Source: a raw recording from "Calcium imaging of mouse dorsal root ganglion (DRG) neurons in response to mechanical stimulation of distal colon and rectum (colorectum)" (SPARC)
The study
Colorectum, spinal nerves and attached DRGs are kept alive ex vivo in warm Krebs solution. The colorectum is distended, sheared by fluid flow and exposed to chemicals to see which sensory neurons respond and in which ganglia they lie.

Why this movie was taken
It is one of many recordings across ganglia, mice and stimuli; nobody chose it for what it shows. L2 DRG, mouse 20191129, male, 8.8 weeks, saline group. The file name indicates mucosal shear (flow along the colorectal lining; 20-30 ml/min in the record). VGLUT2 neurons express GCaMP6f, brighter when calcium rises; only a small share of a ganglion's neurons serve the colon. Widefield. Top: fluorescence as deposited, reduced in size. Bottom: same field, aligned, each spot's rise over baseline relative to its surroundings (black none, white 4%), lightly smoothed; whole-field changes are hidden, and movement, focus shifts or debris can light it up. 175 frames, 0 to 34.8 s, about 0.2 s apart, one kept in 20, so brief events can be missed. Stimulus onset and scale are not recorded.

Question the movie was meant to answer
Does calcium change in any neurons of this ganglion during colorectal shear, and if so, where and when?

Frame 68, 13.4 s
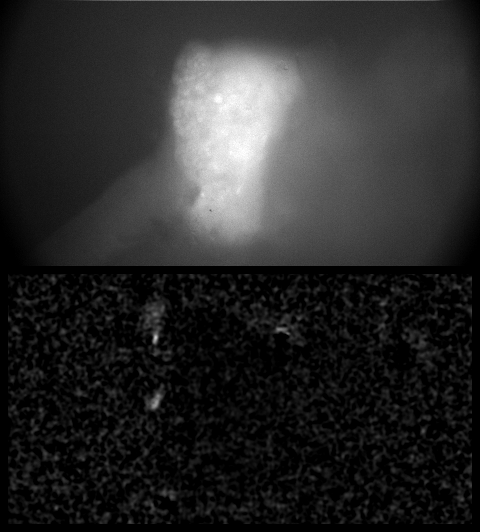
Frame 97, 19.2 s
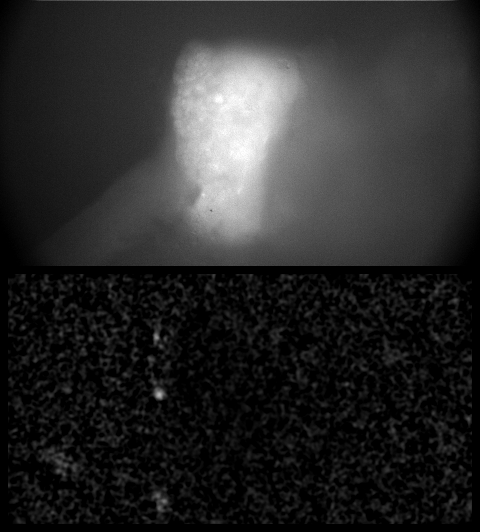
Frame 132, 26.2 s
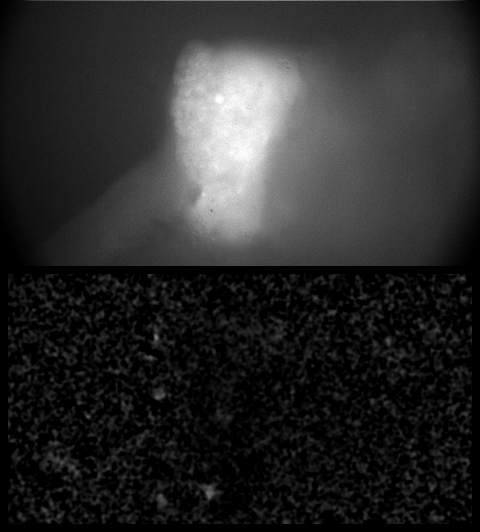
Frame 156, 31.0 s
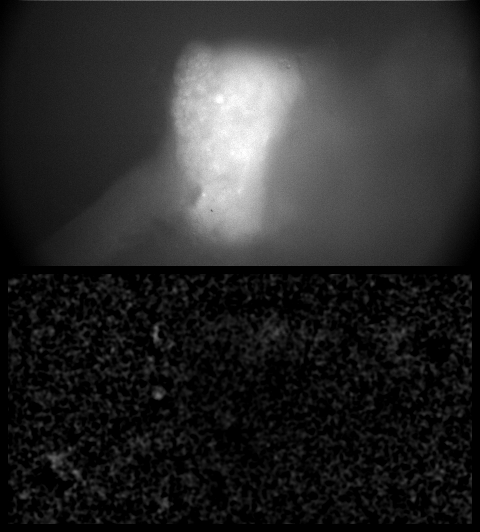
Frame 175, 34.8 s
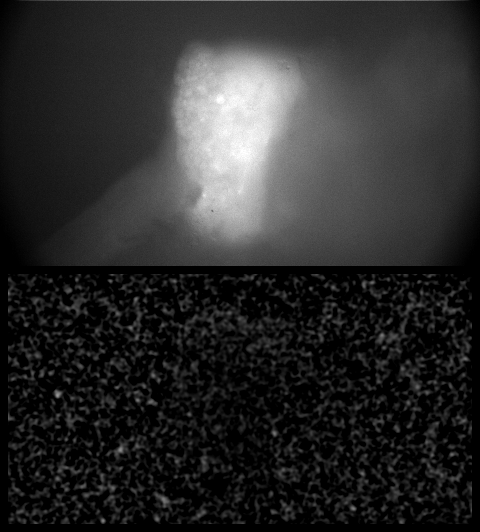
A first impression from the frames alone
One probable neuron shows a nearly eight-second calcium bout. Seen: the patch is present at 21.8, 22.8, 23.8, 24.8, 25.8, 26.2, 26.8 and 27.8 s in one place, while the spots outside the flank slide and nearly vanish around 24.8-25.8 s. The notes measured a rise of about 1.6 percent, peaking at 23.8 s and ending near 29 s. Established: GCaMP6f fades within about a second or so after a brief burst, so a signal this long needs renewed calcium entry. Inference: repeated spikes reached one cell body about three seconds after the rocking quickened, and stopped before the rocking did. That would fit delayed recruitment followed by adaptation, but also a spontaneous bout or a tug on the axon. A purely brief mucosal response would not be expected to last this long. Caution: the rise is small, no cell outline shows, and a surface speck lies close by.

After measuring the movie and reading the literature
One ganglion cell fires in an eight-second bout
In one recording, one faint cell-sized spot in a mouse sensory ganglion brightens for about eight seconds while the tissue is rocked, most likely because a neuron is firing repeatedly, but it also brightened twice well before the bout, and whether the flow through the colon caused any of it is untested.

The claim kept is narrow: one patch, one bout, one movie. What drives it cannot be tested, because flow onset, repeats, full frame rate and colonic label are missing.

The bout is real. In the deposited fluorescence a disc at (209, 226), divided by its surround, brightens at 21.2 s, peaks near 2.1% at 23.8 s and is near baseline by 29-30 s. Its mean, 1.27%, is reached by 0 of 396 control discs, and by 0 of 86 at the same narrow end. The footprint is cell-sized, fixed, and 15 pixels from the speck. Alignment, smoothing and baseline subtraction in the prepared panel did not create it: it appears in unregistered frames, and in odd and even frames separately (1.35% and 1.38%). Keeping one frame in 20 does hide spike times.

Movement is the main worry, since flank spots and one edge pulse with the rocking, and before registration the patch trace correlates with shift. Registration reduces that, and regressing shift, sharpness and brightness leaves 1.06%. The largest rocking, at 6.4 s, leaves the patch dark. Out-of-plane movement was tested only indirectly.

A neuron firing repeatedly is the best reading. In this preparation a single transient lasts 1.31 s and transients sum above 0.5 Hz, so eight seconds implies renewed calcium entry. Individual spikes are inferred, not seen: downward steps in the bout are as common as upward ones.

"Delayed recruitment, then adaptation" is not supported. The patch also brightened at 11.0 s (0 of 486 controls do so at any time outside the bout) and at 12.2 s (4 of 486), before the rocking quickened. Smaller rises at 9.0, 14.6 and 33.6 s are only suggestive, as 10 to 26 of 486 controls match them at some time, so firing after the rocking is not established. No locking to the rocking was found with nine onsets, too few to exclude it. Shear may have driven the cell; loose or independent firing is somewhat likelier.

The bout repeats at this site in 0 of 3 sister movies; one likely brief event occurs in lyr2_1 (1 of 277 controls match). Runs of seven seconds or more occur at other sites in 4 of 5 movies, not screened for artefact.

The nearest paper opened, PMC7991386, reports shear-evoked trains below 2 Hz. Spontaneous activity in control ganglion neurons is also known (PMC11017743). What remains is one weak cell's time course. Full-rate traces aligned to the valve log, with repeated timed shear, would decide the cause.

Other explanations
1. Delayed recruitment then adaptation (first reader), about 8%. For: 1 bout of 1 starts about 3 s after rocking quickens (18-19 s) and fades before it ends. Against: 2 clear events of the patch precede the quickening (11.0, 12.2 s). Needs timed repeats; cannot be run.
2. Movement, focus or speck artefact, about 8%. For: rocking in progress; flank spots and the top-right edge pulse with it; unregistered trace correlates with shift before the bout. Against: regression and control results above; nothing at the largest rocking, 6.4 s. Out-of-plane movement was tested only through sharpness and brightness.
3. Axonal tug exciting the cell, about 5%. No phase locking, n=9; not excluded.
4. Drifting debris or glia, about 3%. Against: return to the same centre at 11, 12 and 21-27 s.

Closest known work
Nearest: PMC7991386 (opened): same preparation, indicator, ganglia and shear, with trains below 2 Hz; differs in pooling cells and not describing bout timing in what was read. What is left as new: only this one weak cell's time course. PMC6513768 (opened in part): same laboratory, L5-S1, a shear response in Figure 3C by caption; baseline return in 1-2 s, summation above 0.5 Hz. PMC11017743 (opened in part): spontaneous activity in mouse L4 ganglion neurons in vivo, 7.9% in saline controls (GCaMP6s); differs in ganglion, anaesthesia and joint/paw models.

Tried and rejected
Translation regression: bout unchanged; fuller regression lowers it to 1.06%. Speck position (-0.31/-0.09) and sharpness (-0.08) do not predict it. Lag correlation with rocking: at most 0.32 in size. Phase locking: Rayleigh R 0.11, n=9, underpowered. My earlier use of the 33.6 s rise as evidence of firing after rocking was too strong: 10 of 486 controls show one as large at some time. Same cell as the lyr2_1 bout at (209, 216): 8-12 px away after about 1 px offset, so probably different. The prepared panel's alignment, baseline, smoothing and local subtraction did not produce the bout: it is in unregistered deposited frames, odd and even separately. Those frames are still reduced in size and one in 20, which hides spike times. Two scripts failed (array size; syntax) and were rerun.

